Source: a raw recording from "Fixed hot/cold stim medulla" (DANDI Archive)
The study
The authors warm and cool water flowing past live larval zebrafish while imaging, to ask how medulla neurons represent hot and cold. Hindbrain planes were recorded one after another, each during its own run of the same roughly 18 min temperature sequence.

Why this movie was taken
It is one plane (index 13) of fish 94 (5 days old, nac -/-; Elavl3-H2B:GCaMP6s), one recording of many, not chosen for what it shows. Nuclear GCaMP6s makes each neuron's nucleus a small spot, brighter when the neuron is active. One grey panel, aimed at the medulla, possibly including neighbouring regions; 0.893 µm pixels. Each of 171 frames averages 15 raw frames (6.3 s), so faster events are blurred; 0-1068 s. Lightly smoothed, fixed contrast, no motion or bleaching correction; speckle is photon noise, focus may drift, orientation may be rotated or mirrored. Approximate water temperature (°C): 24.6 to 34 s; 19.2 at 80; 24.9 at 110, held to 141; 30.2 at 170; 28.5 at 197; 32.9 at 225; near 32 to 311; 19 at 415, near 18.5 to 500; 25 from 544 to 630; near 31.5 from 668 to 735; 25 from 812 to 869; near 18.5 from 926 to 973; 28 from 1012 to 1030; 25.3 at 1053; 28.4 at 1068.

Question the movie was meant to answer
Do nuclei in this plane change brightness with water temperature or its changes, and if so which, where and when?

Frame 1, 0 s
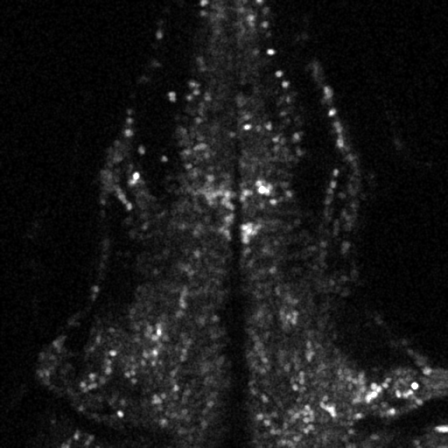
The medulla links sensory input to swimming and also receives signals from the body and the rest of the brain. In larval zebrafish, trigeminal and other somatosensory neurons carry skin temperature into the hindbrain; earlier heating experiments found hindbrain cells that rise or fall with temperature, some following its level and others its rate of change. Firing lets calcium into a neuron, and some reaches the nucleus, where H2B-bound GCaMP6s reports it with a lag of seconds. The warming and cooling flow will test whether cells here prefer hot, cold or change itself, and whether they adapt during holds.

The brain is now near its starting temperature, about 24.6 °C. Nuclei fill both halves of the hindbrain on either side of the dark midline; the tissue narrows at one end, probably toward the spinal cord, and broadens at the other, probably rostral. Most nuclei are dim, but bright clusters flank the midline midway along, the strongest on one side, and others lie in the broad lateral tissue. Strings of bright nuclei along the outer margins may lie outside the brain proper. One frame cannot separate ongoing firing from high indicator expression, so none of these cells can yet be called thermosensitive.

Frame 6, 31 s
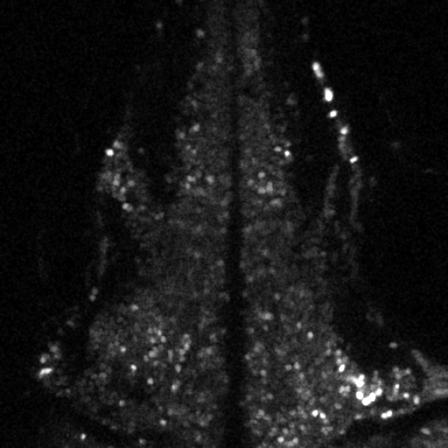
The water stays near 24.6 °C through this interval, so the hindbrain is at rest thermally and nothing here can be a temperature response. The apparent silencing of the paired midline clusters is mostly a change in which cells are being sampled. They shine at 0 and 6 s, fade at 13 s, partly return at 19 s, then are nearly gone by 31 s. Over the same time, nuclei toward the narrow, probably spinal end are replaced by others, bright nuclei appear along one outer margin, and the lateral cell groups change outline. A falling calcium signal would dim nuclei but leave the tissue's anatomy alone, so the brain has probably shifted in depth, back and forth, as the larva moved or settled. Some spontaneous firing may be mixed in.

A bright group in the broad lateral tissue on one side remains bright, though its individual nuclei change. Temperature responses will need cells that stay recognisable while their neighbours hold steady.

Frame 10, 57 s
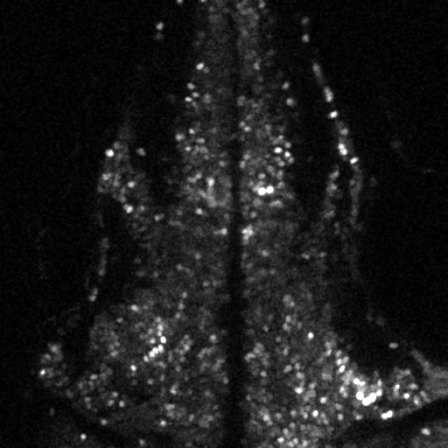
The water starts cooling at about 34 s and is probably near 22 °C by 57 s, and the hindbrain gives its first plausible cooling response, after an early stretch confused by movement. Between 31 and 44 s, nuclei become brighter or sharper on both sides of the caudal hindbrain: two neighbours on one side, groups along both lateral edges, and a small pair of clusters beside the midline. Most of this happens when cooling has barely begun, and the outer-margin string exchanges bright spots, so the brain has probably shifted in depth again.

From 44 s the anatomy holds steady, so what changes is probably firing. Brightness rises by about a tenth in both the caudal and rostral hindbrain, without nuclei being exchanged. Two small nuclei in the lateral tissue, on the bright neighbours' side and just rostral to them, are barely above background at 44 s and stand out by 57 s. They could be driven by falling temperature or by cold itself; spontaneous activity could do the same. Reappearance of the same cells at the next cooling would be the test.

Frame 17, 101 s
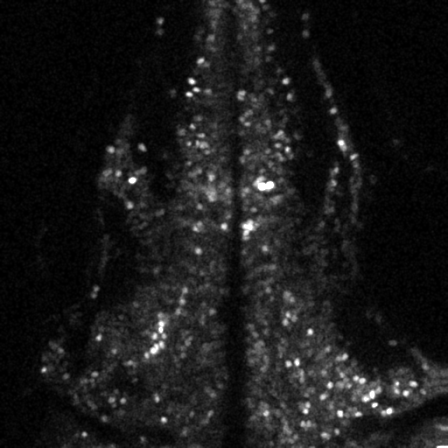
The hindbrain passes through its coldest point, about 19 °C at 80 s, and by 101 s has rewarmed to roughly 23 °C, and activity peaks around the end of cooling. The lateral pair that appeared during cooling is brightest at 75-81 s, falls to about half by 88 s and is gone by 101 s. The caudal tissue stays recognisable as it fades, so loss of a cooling or cold signal explains this better than depth. The hindbrain as a whole is also brightest at about 69-81 s and then dims.

Many nuclei in the broad, probably rostral tissue on one side are bright through 75 s and fade as the water warms. Cold-driven firing ending would do this, with calcium clearing over seconds. However, different rostral nuclei come into view at 75 and 88 s, the tissue shifts slightly along its length and the outer-margin string dims, so depth probably explains part of that loss.

The two bright caudal neighbours and the cluster beside the midline instead remain bright, or brighten, during rewarming, as does a chain of nuclei in the opposite rostral half. Persistent firing, sensitivity to warming or better focus could explain them.

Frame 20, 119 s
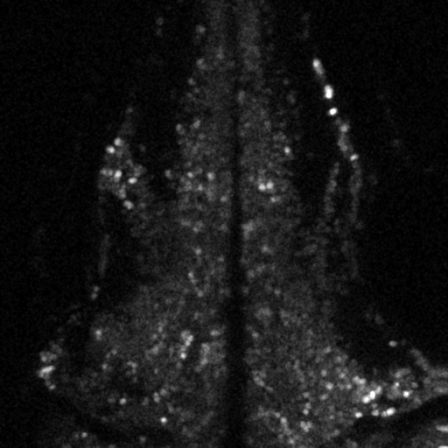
The water finishes rewarming to about 25 °C near 110 s, so cells driven by warming itself should fall silent around now. The two bright caudal neighbours and the cluster beside the midline do fade, holding steady to 107 s, dimming at 113 s and much weaker by 119 s. That timing fits a rate-of-warming response, and nuclear GCaMP6s could decay this fast.

The brain also changes depth over the same seconds, and this probably explains most of the loss. The rostral chain gives way to a different group of nuclei nearer the midline, most bright caudal nuclei vanish together on both sides, and new nuclei appear in the lateral cell group beside the hindbrain, possibly a cranial ganglion. Spots along the outer margin brighten strongly, much as they did before cooling began.

The two neighbours remain recognisable, so they are still worth following, but their dimming cannot yet be called a temperature response. The steady hold ahead may separate movement from firing.

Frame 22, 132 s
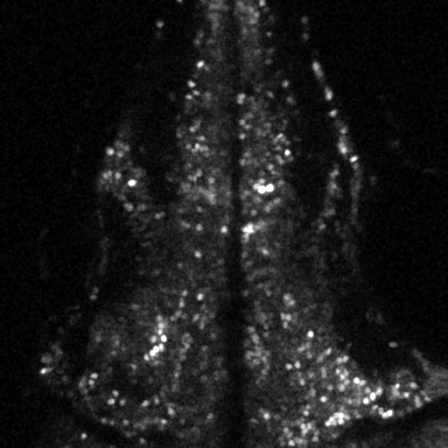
The water is held near 24.9 °C throughout, so a cell driven only by warming should stay quiet, yet the nuclei that faded at the end of rewarming come back. The two caudal neighbours regain brightness by 126 s and shine strongly by 132 s, together with the cluster beside the midline and scattered nuclei on both sides of the narrow caudal hindbrain. This weakens the rate-of-warming reading of their dimming at 113-119 s, which was probably mostly a change in depth.

The anatomy supports that. In the rostral half, the chain of bright nuclei returns at 126 s while the more medial group is still visible, then dominates as that group fades by 132 s. The outer-margin string loses brightness at its caudal end, and many nuclei sharpen in the opposite rostral tissue. The brain has probably drifted back toward its plane during rewarming. Spontaneous or persistent firing may add to the neighbours' brightness, but a shared return under constant temperature is no thermal response.

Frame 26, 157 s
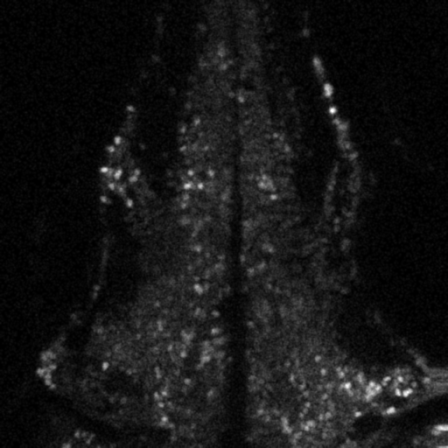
The hindbrain starts its second warming near 141 s and reaches roughly 28 °C by 157 s, but a depth change again hides any response. Through 144 s the anatomy holds: the caudal neighbours, midline cluster and rostral chain stay recognisable. Within that steady view, a packed band of rostral nuclei beside the midline brightens by 138 s, before warming begins, so this is probably spontaneous firing or a slight refocus rather than heat detection.

At 151 s nuclei in both halves dim together, and by 157 s the neighbours, chain and band are nearly lost. Different nuclei occupy the opposite medial rostral tissue, the lateral cell group has new members, and the rostral border has changed shape. Widespread inhibition could dim cells but not rearrange tissue. The view resembles that at 119 s, suggesting the brain moves between similar depths. Movement coinciding with warming could reflect thermal expansion of the mount or a heat-evoked struggle; the frames cannot distinguish them.

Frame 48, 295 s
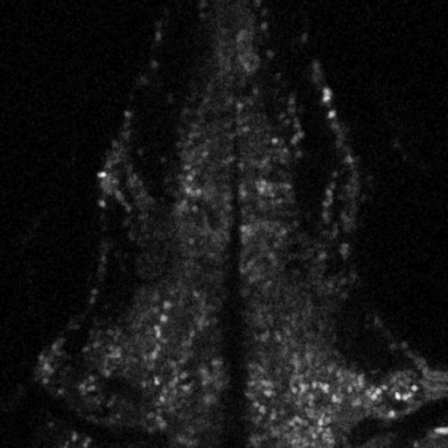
The hindbrain warms past 30 °C, cools slightly, then reaches about 33 °C at 225 s and is held near 32 °C, without a convincing response to sustained heat. The broad rostral tissue opposite the nuclear chain contains many visible nuclei by 201 s and through the hot hold, and their brightest members keep changing. Yet this region was brighter at 25 °C before warming: it lost about a fifth of its brightness as the water warmed to 30 °C, and in the hot hold stays below its earlier level. Heat may drive some cells there, but the population as a whole is not switched on by it.

Depth interferes throughout. The lateral cell group stays bright to 226 s, then is reduced to one strong nucleus by 251 s and stays so, while a row of nuclei emerges along the opposite caudal margin. The chain, or part of it, shows at 182-201 s, is lost at 226 s and is strong again by 295 s, so it does not follow temperature. A column of caudal nuclei beside the lateral group is bright at 251 s and fades by 270 s at constant heat; adaptation could explain this, as could a small shift.

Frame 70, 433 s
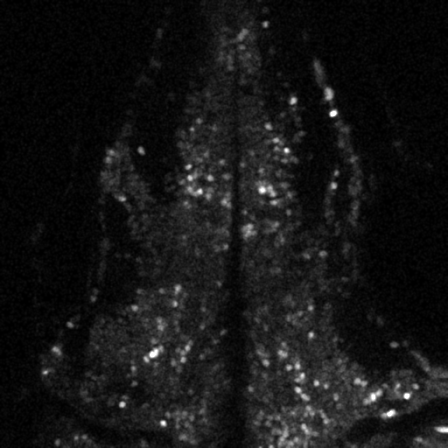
The hindbrain cools from about 32 °C to 19 °C, and the lateral pair that fired during the first cooling fires again. It rises from background at 332-339 s (about 29 °C), stays bright through 420 s, and dims by 433 s as cooling stops. It therefore starts while the water is still warm, which suits a falling-temperature signal better than a detector of cold.

Other cells follow different courses. The two caudal neighbours strengthen from 339 s and stay bright at 433 s, joined by nuclei across the midline that are strongest at 408-433 s, near the coldest point. Landmarks hold fairly steady from 390 s, so firing probably contributes to this late rise, along with a modest brightening of the whole hindbrain that peaks at about 408-414 s. The neighbours also shone at a constant 25 °C, so cold is not their only explanation.

Nuclei near the spinal end peak around 364 s and fade before the cold is reached. They could signal falling temperature too, but the rostral chain gives way to a compact cluster around 339 s and the tissue slides rostrally, so a depth shift is likely.

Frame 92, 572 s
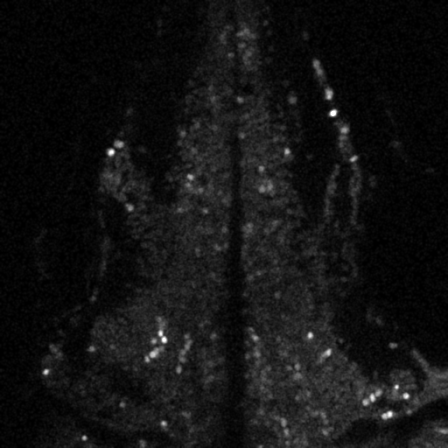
The hindbrain's case for cold-sensitive caudal cells strengthens here. The two neighbours stay bright throughout the hold near 18.5 °C, then weaken as warming begins after about 500 s: already dimmer by 515-521 s (about 21 °C), while the rostral nuclei still match those of the hold, and much dimmer by 528 s (about 23 °C). The plane changes abruptly between 521 and 528 s, which probably adds to that loss. At 572 s (25 °C), however, the view again resembles the end of the hold, yet the neighbours remain faint. Loss of cold drive is therefore likely, although their brightness at 25 °C near 130 s shows that cold is not their only influence.

Many other caudal nuclei fade during the hold itself, suggesting adaptation or a response to falling temperature, with some depth change. The lateral pair is already at background by 452 s and stays silent in the cold, as a falling-temperature signal should.

A rostral column beside the midline, on the neighbours' side, does the opposite of the cold candidates, appearing by 528 s, strongest around 547 s as warming ends, and weaker by 572 s. This fits a warming-rate response, but both its appearance and its fading coincide with depth shifts.

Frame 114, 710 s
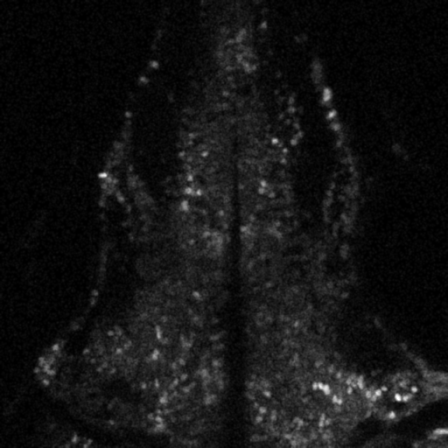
The hindbrain stays quiet and stable at 25 °C until about 630 s, then enters a new pattern as it warms to 31.5 °C. Before the warming, the compact rostral cluster keeps its members through 616 s, and a medial band beside it grows clearer at constant temperature. The column seen at 547 s lies across the midline from that band; it fades further but does not disappear at constant 25 °C, so warming cannot be all that makes it visible.

By 641 s the compact rostral cluster is fading, and by 666 s many nuclei light up across the rostral tissue, most densely opposite that cluster, beside the lateral tissue, where brightness rises by more than a third. Fewer nuclei stand out by 685-710 s, although a bright group persists, as expected of a phasic response with a sustained remainder. The same region dimmed during the first warming, however, so this is not yet a consistent response to heat or warming.

The lateral cell group and margins also change shape during warming, so different cells are being sampled. Tissue movement has now accompanied every large warming, sliding the brain toward its narrow end, which makes a temperature-linked mechanical cause more plausible.

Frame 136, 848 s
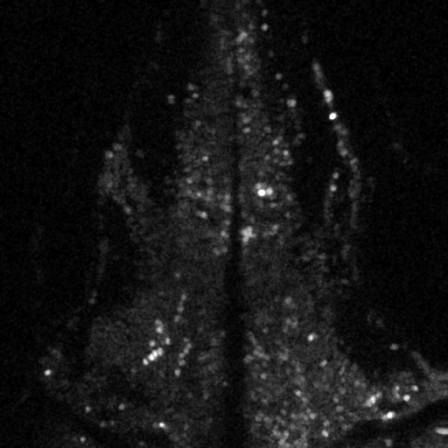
The hindbrain cools from 31.5 to about 25 °C between 735 and 812 s, and the lateral pair of nuclei fires for a third time. It begins to rise at 760-766 s, is fully bright by 772 s (about 29 °C), stays bright at 804 s, dims by 823 s and is almost lost by 848 s, after cooling ends. The neighbouring landmarks largely hold from 779 s, so a depth change explains this fading poorly. Because the water never falls below 25 °C, the cells cannot need cold; falling temperature is the better explanation. Medial rostral nuclei on the same side also peak near 804 s and then weaken, as a phasic response would.

The group near the spinal end repeats its earlier behaviour, brightening from about 753 s, peaking near 790 s and fading by 848 s, although the tissue is again displaced rostrally.

The heat-associated bright group survives to 754 s but is gone by 779 s, when the compact rostral cluster returns and tissue outlines change, so loss of heat drive and a depth shift cannot be separated. The caudal neighbours and midline cluster brighten by 804 s and stay bright at a constant 25 °C, which weakens the case for the neighbours as simple cold sensors.

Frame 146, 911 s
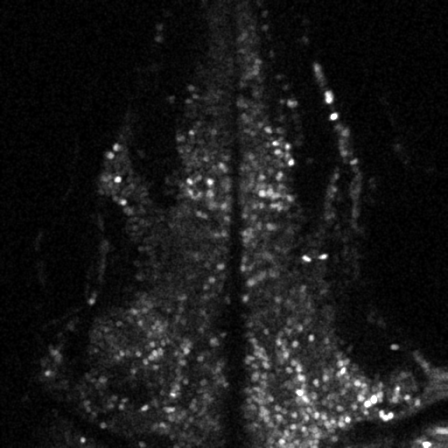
The hindbrain cools from 25 °C after about 869 s to roughly 20 °C by 911 s, and cells probably driven by falling temperature fire again. The lateral pair, faint at constant 25 °C, reappears by 892 s and is brightest at 911 s. Having now fired in all four large coolings, in the same place beside steady landmarks, it is the strongest candidate so far. The coming cold hold can test it again.

A rostrolateral group opposite the compact cluster responds sooner, brightening by 880 s, peaking around 892-898 s and easing slightly by 911 s while its neighbours still rise. That resembles a phasic response, and activity here during cooling argues against a heat-only region.

By 911 s brightening has spread to many nuclei on both sides. The compact cluster is dim, nuclei fill formerly smooth tissue around it and the midline cluster is nearly lost, so a depth shift contributes. The caudal neighbours also weaken as cold deepens, further undermining their reading as simple cold sensors, though the shift may hide them.

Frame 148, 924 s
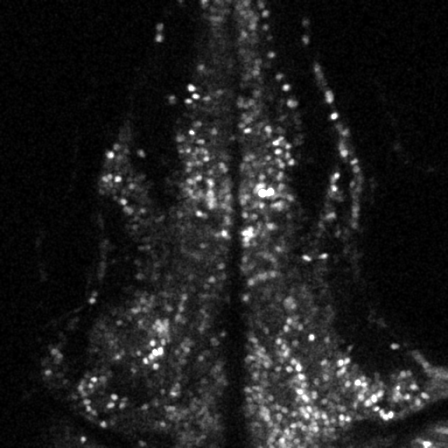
The hindbrain reaches its cold plateau, from about 20 °C to near 18.5 °C, and much of it becomes active together. In the caudal half, brightness climbs by nearly a third between 911 and 924 s, spread over nuclei on both sides, while the arc of nuclei beside the midline and other landmarks stay in place. Lost focus or new sampling explains that poorly, so a broad drive as the water approaches its coldest is likely. The first cooling to 19 °C ended with a similar, smaller rise; the cooling that stopped at 25 °C did not.

Some depth drift adds to it. The compact rostral cluster and midline cluster return together through 917 and 924 s, while other nuclei emerge around the rostral border, the lateral cell group changes members and the ring of caudal nuclei opposite the two neighbours loses its outline.

The two caudal neighbours strengthen at each step and are now among the brightest cells, so their weakening at 911 s was probably the depth shift hiding them. The lateral pair stays visible but dims slightly by 924 s. That would suit a cooling-rate response, but cooling has barely ended; the hold should tell.

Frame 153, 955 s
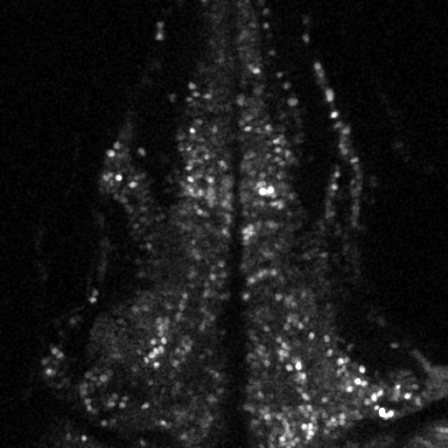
The hindbrain is now held near 18.5 °C, and its lateral pair of nuclei behaves as cooling-rate cells should: bright through 930 s, dimmer at 936 s, faint by 949 s and nearly lost by 955 s, although the water stays cold. The arc of nuclei beside the midline, the midline cluster and the compact rostral cluster remain recognisable as the pair starts to fade, so depth alone explains this poorly. A steady cold sensor should have kept firing; rapid adaptation to cold would look similar, though the pair's fading after cooling to 25 °C also fits a response to the fall.

The two caudal neighbours stay bright, consistent with sustained cold drive. Around them, many caudal nuclei and the midline cluster are strong at 930-936 s and weaken by 955 s, as does the small group near the narrow caudal end. This resembles the fading in the previous cold hold and suggests adaptation, but new nuclei beside the midline and smoother lateral rostral tissue show that some depth drift contributes.

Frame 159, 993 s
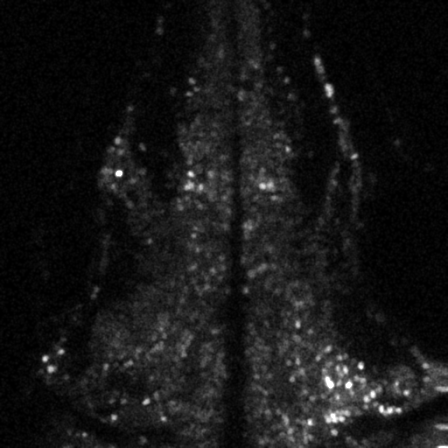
The hindbrain holds its cold pattern near 18.5 °C, then loses most of it about 20 s after warming starts at roughly 973 s. The caudal neighbours stay bright through 986 s, and a nucleus across from the midline cluster switches on at 967 s against steady landmarks, probably spontaneously or as a late recruit. By 993 s (about 23 °C) the neighbours are much dimmer, near the temperature at which they dimmed in the previous warming. That fits loss of cold drive, but this time the midline arc and compact cluster fade too, lateral outlines blur and tissue slides toward the narrow end, so a depth shift explains much of the loss.

The rostrolateral tissue opposite the compact cluster does not go quiet with the rest. Scattered bright nuclei there in the cold give way at 986-993 s to a dense group of different nuclei, while the brightness of the region as a whole hardly changes. This region also lit up in the previous warming, so some of the new cells may respond to rising temperature, but an exchange of sampled cells explains the switch at least as well.

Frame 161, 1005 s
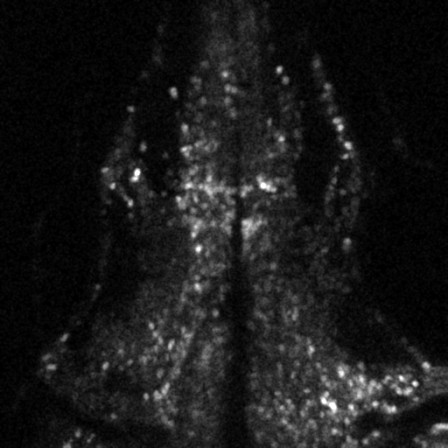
The hindbrain keeps warming, from roughly 23 to 26 °C, and the rostrolateral region remains active. By 999 s bright nuclei spread from the dense group toward the midline and farther laterally, and the region is still crowded at 1005 s. Its individual members change from frame to frame and its total brightness stays close to what it was in the cold, so a warming-associated population is possible but not shown. The matching tissue across the midline stays sparser, from one-sided activity or a tilted plane, although one nucleus there is newly bright in both frames.

Movement clearly contributes. The lateral cell group shows different bright nuclei in each frame, and a caudal group beside the midline fades at 999 s, then returns at 1005 s. By then a band of nuclei bridges the formerly dark midline, with a bright wedge just rostral to it. Firing cannot close an anatomical gap, so the brain has probably shifted to another depth, pushed by the warming itself or by a struggle. The sudden caudal brightening therefore cannot be counted as a heat response, nor does it test whether the two cold candidates lost their drive.

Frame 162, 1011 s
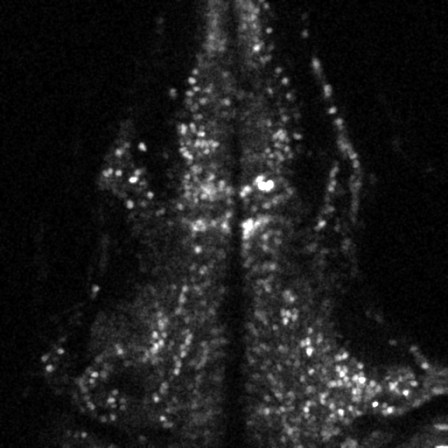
The hindbrain has warmed to about 28 °C, and another depth shift probably explains most of what brightens. The dark midline reopens where the band of nuclei had bridged it and now divides the narrow caudal end too, while sharp nuclei appear along both lateral edges of the caudal hindbrain. The lateral cell group again changes members, and the string along one outer margin becomes nearly continuous. Firing alone cannot rearrange anatomy like this.

A compact group beside the midline, already bright at 1005 s, becomes much brighter in place, as does the wedge just rostral to it. Warming-driven or struggle-related firing may contribute, but better focus would do the same. Whether this group includes the earlier cold-candidate neighbours is uncertain; if it does, simple cold drive cannot explain it.

The rostrolateral population stays active, still denser than its counterpart across the midline. Warming is only now ending, so the coming hold can test whether it follows the rise or the heat.

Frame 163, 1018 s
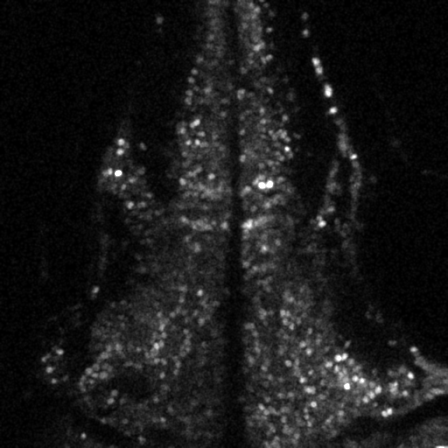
The hindbrain has just reached its hold near 28 °C, but the plane is still moving, so the widespread dimming is not a clean end of warming drive. Nuclei along both edges of the caudal hindbrain and the rostral chains fade or disappear, while finer nuclei appear beside the midline and in the lateral rostral tissue. The lateral cell group swaps members again, and the outer-margin string breaks into separate bright spots. Lost firing could not replace cells this way.

The compact group beside the midline shrinks to two very bright adjacent nuclei that stay in place, while the wedge just rostral to it dims. These look like the two caudal neighbours of earlier notes; if so, their strong signal at 28 °C argues against simple cold drive, and depth or spontaneous firing explains much of their history.

The rostrolateral population stays active with altered membership. Only about 6 s into the hold, slow decay of nuclear GCaMP6s could still carry the warming response, so rate and heat remain unseparated.

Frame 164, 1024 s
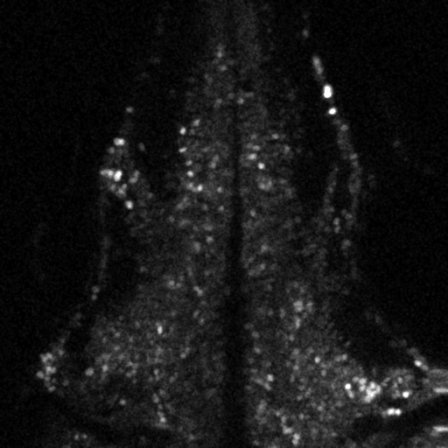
The water is still held near 28 °C, so the hindbrain's abrupt change is mostly another shift in depth, not the end of a warming response. The two very bright caudal neighbours vanish within about 6 s, leaving a faint blur near their place, while the wedge and bands of nuclei just rostral to them disappear too. Nuclear GCaMP6s could lose some signal that quickly, but different nuclei now appear on both sides of the midline, the narrow caudal end dims as a whole and the lateral cell group brightens with changed members. The same combination accompanied the losses at 119 and 157 s, supporting movement between recurring depths.

In the rostrolateral tissue, the broad scatter of active nuclei thins toward the midline, leaving a compact, very bright group at its lateral edge. A phasic response fading to a sustained, heat-driven remainder would look like this, as in the previous warming, but the shifted plane may simply sample fewer of those cells.

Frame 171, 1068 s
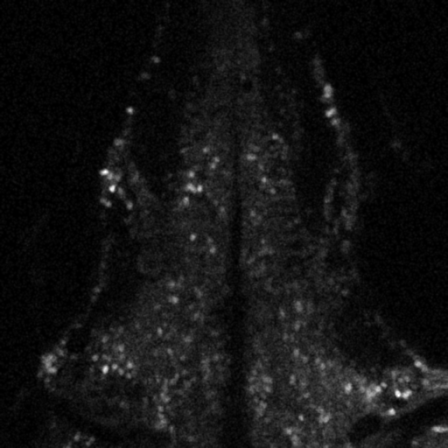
The hindbrain cools from 28 to about 25.3 °C between 1030 and 1053 s, then rewarms to 28.4 °C, and its compact rostrolateral group does not track either change closely. The group stays very bright through 1043 s and only slightly eases by 1055 s, after the cooling has ended, then weakens and is dimmest at 1068 s despite rewarming. Delayed indicator decay after heat drive ended could explain the start, but a heat or warming response should have recovered by the end. A pair of nuclei caudal and medial to it fades similarly, strongest at 1030-1043 s and nearly lost by 1062 s.

Across the midline, a small rostrolateral cluster does follow the swing: bright at 1030 s, dimmer as the water cools, and brightest at 1068 s on rewarming. Its strongest nucleus seems to be the one that lit there at 999-1005 s, during the previous warming. It is therefore a candidate for warmth or rising temperature, though resting on two warmings seen in an unstable plane.

The midline and lateral cell group hold better than before, though the lateral members flicker and a dark gap opens at the rostral border by 1068 s, so slight drift remains. Caudal nuclei fade gradually too. Overall, the lateral pair firing during cooling remains this plane's best-supported response; heat-preferring cells stay unproven.

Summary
The medulla receives skin-temperature signals and links them to swimming. Neurons that fire take up calcium, and H2B-GCaMP6s reports it in their nuclei seconds later. Activity here was scattered, differed between the two sides, and was repeatedly hidden when the brain moved between depths (119, 132, 157, 528, 993-1024 s).

The clearest response came from a lateral pair of nuclei. It brightened in all four large coolings (50-88, 339-420, 772-810, 892-936 s), then faded when cooling stopped or reversed, whether the water was rewarming (94-101 s), near 25 °C (823-848 s) or still cold (433-452, 936-955 s). This suggests a signal for falling temperature.

The hindbrain as a whole also brightened toward the end of each cooling to about 19 °C (peaks near 75, 410 and 930 s) and dimmed afterwards, but not in the cooling that stopped at 25 °C. In the first and last of these the same nuclei brightened in place, and two other planes of this fish did the same.

Two caudal neighbours stayed bright in the cold (433-503, 924-986 s) and dimmed on warming (515-528, 993 s), but also shone at 25 °C (132, 848 s) and probably at 28 °C (1018 s), so another input or spontaneous firing contributes. The rostrolateral population brightened in one warming (666 s), dimmed in another (151-170 s), was active during cooling (880-898 s), and changed members rather than total brightness at 986-1005 s.

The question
Yes for cooling, not convincingly for heat. The lateral pair follows the fall in temperature: it starts at about 29 °C in the two coolings from heat and near 22 °C in those from 25 °C, and falls silent in the hold that follows. Among about 470 bright nuclei, one member of the pair matched cooling rate best (correlation 0.76), above anything found when the temperature record was shifted in time (at most 0.64). Adaptation of the sensory input would look much like a rate response. A broad, adapting rise near 19 °C is also well supported, though its size is uncertain because depth changed too. Sustained cold drive of the two caudal neighbours is weaker, because they also brighten without cold. No nucleus clearly followed warming rate. Some nuclei were brighter in heat, but the plane itself shifts with temperature, so heat preference stays unproven. For the same reason the responsive cells cannot be counted or mapped reliably.

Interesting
1. Three coolings to about 19 °C were followed by a hindbrain-wide rise, while the cooling to 25 °C was not. The drive may need cold as well as falling temperature, or a fast enough fall, since the 25 °C cooling was also the slowest. Confidence is moderate: a plane from another fish showed little of it. Cooling at one rate to several end temperatures would separate the two.

2. The brain slides along its length with the rate of temperature change, toward the narrow end on warming and back on cooling (correlation 0.77, lagging about 6-13 s), and two other planes of this fish do likewise. I am fairly sure of the movement. Its smooth, repeated course favours expansion of the mount or tissue over struggling, though it does not prove it. Fixed beads in the gel, with a paralysed fish and tail recordings, would test this.

3. The lateral cell group, possibly a cranial ganglion, has different bright members at 132, 710, 993 and 1068 s. Sensory neurons might be relaying temperature, but sampling at different depths explains much. Confidence is low; volumetric imaging with a ganglion marker, then ablation, would test it.

